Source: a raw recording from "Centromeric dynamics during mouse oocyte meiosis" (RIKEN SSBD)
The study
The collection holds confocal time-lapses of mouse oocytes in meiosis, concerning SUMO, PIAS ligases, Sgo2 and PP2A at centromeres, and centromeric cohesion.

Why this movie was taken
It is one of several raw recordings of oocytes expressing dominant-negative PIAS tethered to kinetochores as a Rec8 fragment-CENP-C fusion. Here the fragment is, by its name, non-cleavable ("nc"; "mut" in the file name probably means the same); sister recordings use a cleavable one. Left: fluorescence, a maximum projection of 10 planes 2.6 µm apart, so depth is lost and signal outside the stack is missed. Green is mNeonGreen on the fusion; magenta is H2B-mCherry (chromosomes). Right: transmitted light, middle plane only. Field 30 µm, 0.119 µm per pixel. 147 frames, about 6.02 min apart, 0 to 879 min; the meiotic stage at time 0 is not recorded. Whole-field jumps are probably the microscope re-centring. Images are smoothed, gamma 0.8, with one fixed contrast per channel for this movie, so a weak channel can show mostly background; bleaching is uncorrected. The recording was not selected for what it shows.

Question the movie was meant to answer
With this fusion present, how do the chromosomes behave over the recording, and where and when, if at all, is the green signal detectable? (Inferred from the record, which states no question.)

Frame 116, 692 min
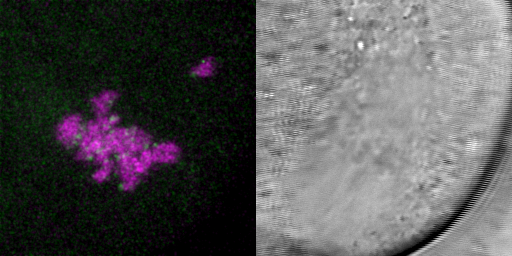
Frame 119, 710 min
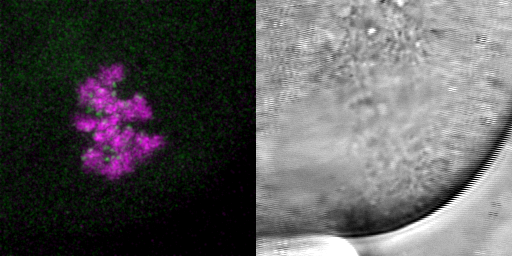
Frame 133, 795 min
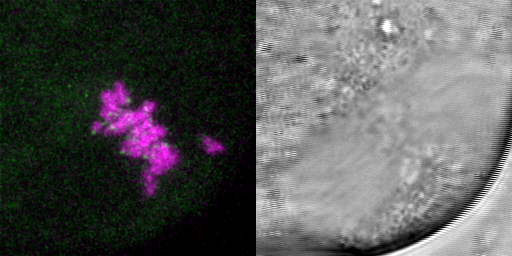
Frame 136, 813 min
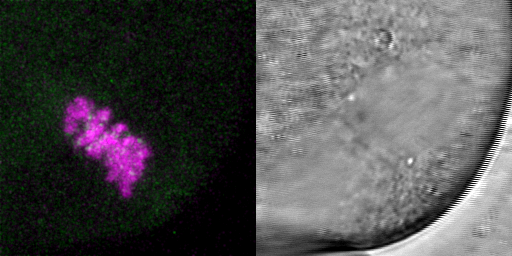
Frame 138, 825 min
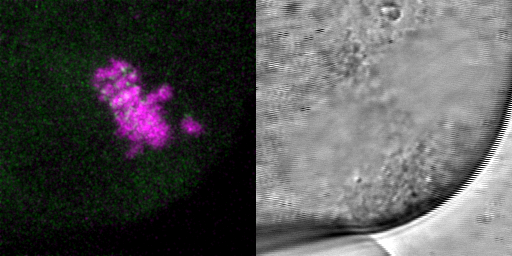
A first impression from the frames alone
Chromosomes or chromatids repeatedly leave a meiosis II plate that otherwise persists. Seen: from about 656 min one or two H2B bodies lie off the plate again and again, on both sides (722, 753, 777, 795, 825, 879 min). Some are 11-14 µm from the plate centre, and the plate often has none between episodes. Known: a normal metaphase II arrest keeps chromosomes near the equator, and a half-spindle is roughly as long as the farthest excursions, so some bodies may reach a pole region. Inference: centromeric cohesion or bi-orientation fails for a few chromosomes at a time while the arrest holds. The earlier notes report strays in two sister oocytes with the non-cleavable fusion and none late in two with the cleavable one, which points to the persistent tether. The numbers are small, and no recording lacks the fusion.

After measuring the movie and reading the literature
Single chromatids seem to stray from meiosis II plate
In four of four mouse eggs carrying one version of a SUMO-ligase blocker at their centromeres, pieces about half a chromosome in size detach from the second meiotic plate over and over, as expected if sister chromatids came apart early, but only one usable comparison egg was available.

What is missing comes first: no kinetochore count, no egg without the fusion, and only one informative cleavable egg. Cause is therefore inferred.

A normal metaphase II mouse egg keeps its centromeres within about 1.9 µm of the spindle equator (PMC6680117). This egg, expressing a dominant-negative SUMO ligase fused to CENP-C through a supposedly non-cleavable Rec8 fragment, does not. After anaphase I near frame 82 it forms a plate that persists to the end, yet small chromosome bodies leave it again and again. They were detached by at least 1 µm in 23 of 41 frames, reached 14 µm from the plate centre, and appeared on either side, sometimes both at once. Projection can hide a body or shorten an excursion but not create one; planes 2.6 µm apart can also miss bodies, so gaps between episodes are not all proven returns. One return, over frames 113-119, was followed.

The bodies resemble single chromatids. At one threshold their medians are 2.5 µm² and 3.4% of chromosomal fluorescence, against 5.2 µm² and 7.0% for fifteen loose prometaphase II bodies in the same egg. That reference is broad and may include clusters. A body that becomes two between frames 121 and 122 fits separation, or two overlapping bodies parting.

Late strays occur in 4 of 4 non-cleavable eggs (23/41, 41/66, 26/39 and 10/39 frames) and in 0 of 1 informative cleavable egg (0/44). As eggs, that contrast is not significant (p = 0.2). The weakest non-cleavable egg, L16, strays beyond 3 µm in only 3 frames, L18 is contaminated by probable polar-body chromatin, and the cleavable egg had far-off bodies in prometaphase II. Green foci stay above background late in both constructs, so a difference in tether persistence, on which the first interpretation leans, was not shown.

Early loss of centromeric cohesion in some chromosomes is the best explanation (about 0.75); whole chromosomes failing to bi-orient is the main rival (0.15). Progressive fatigue is not general, since strays rise with time in one of four eggs.

The finding is ordinary. Ding et al. 2018, the probable source, could not be read, but PMC12436617 cites it for SUMO and PIAS maintaining pericentromeric cohesin after anaphase I. The nearest paper opened, PMC9858517, already shows single chromatids dispersing and often realigning in metaphase II eggs with partly degraded Rec8. What remains is the same behaviour under a perturbation meant to cause cohesion loss.

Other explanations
(1) Whole dyads failing bi-orientation without cohesion loss. For: a CENP-C fusion at kinetochores could disturb attachment; prometaphase II bodies of dyad size also lie far off, even in cleavable L33; body size is biased by plane spacing. Against: late strays have about half the area and flux of loose prometaphase II bodies in the same movie. About 0.15. 
(2) Effect of overexpressed CENP-C fusion, imaging or injection, independent of PIAS inhibition. This concerns the trigger and could act through cohesion loss or attachment. For: no oocyte lacks the fusion. Against: L33, related fusion and same imaging, 0/44 frames, but n = 1. It cannot be excluded; about 0.08 as a cause without cohesion loss. 
(3) Cohesion fatigue in a prolonged arrest (known in mitotic cells, PMC3149067): a form of cohesion loss, so not counted separately. A steady rise with time is not the rule: L20 is 9/15, 8/15, 6/11; L16 5/14, 3/14, 2/11; L18 13/13, 8/14, 5/12; only L13 rises (1/15, 8/15, 12/15, 15/15) and then has 3/6. L33 held its plate through 7.2 h after anaphase I. 
(4) Projection, polar-body chromatin or drift. For: some L18 bodies are probably polar-body chromatin. Against, in L20: bodies are followed out of and into the mass, and projection only shortens distances. About 0.02 for L20.

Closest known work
Nearest, PMC9858517 (opened): live metaphase II mouse eggs with Rec8 partly degraded; single chromatids separate, disperse and often realign. Same behaviour and stage; differs in trigger (Rec8 removal, not centromeric SUMO inhibition) and length (3 h). What is left as new is at most that the same behaviour follows this perturbation and lasts for hours, and the source paper may already show that. 
PMC12618256 (opened): graded Rec8 degradation gives a few single chromatids per egg; different trigger. 
PMC12436617 (opened): cites Ding 2018 for SUMO/PIAS and cohesin maintenance; own work on separase inhibition. 
PMC6680117 (opened): normal metaphase II baseline. 
PMC3149067 (opened): uncoordinated cohesion loss and scattering in prolonged mitotic arrest. 
PMC8629431 (opened), PMC8013787 (opened): single chromatids after altered Rec8 cleavage or APC/C activation; excursions not found in the passages read. 
PMC5454377 (abstract only): premature separation in aged meiosis II oocytes.

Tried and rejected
Flux share as a direct chromatid count: overlap in the projected plate inflates it (expected 2.5% per chromatid, 5% per dyad; found 3.4% and about 7%), so only ratios are used. L35 as a second control: no anaphase I in the frames viewed. Green foci as evidence that only the non-cleavable tether persists: came out against it, 15.9 foci per late frame in L33 against 17.7-23.2 in the non-cleavable oocytes, with about 1 in control rings; red bleed-through and per-movie contrast were not excluded. Strays rising with time: true of L13 only, not of L20, L16 or L18. L18 counts are an upper bound (polar-body chromatin). The late window (25 frames after anaphase I) was chosen by me after viewing the movies, and scoring was not blind.

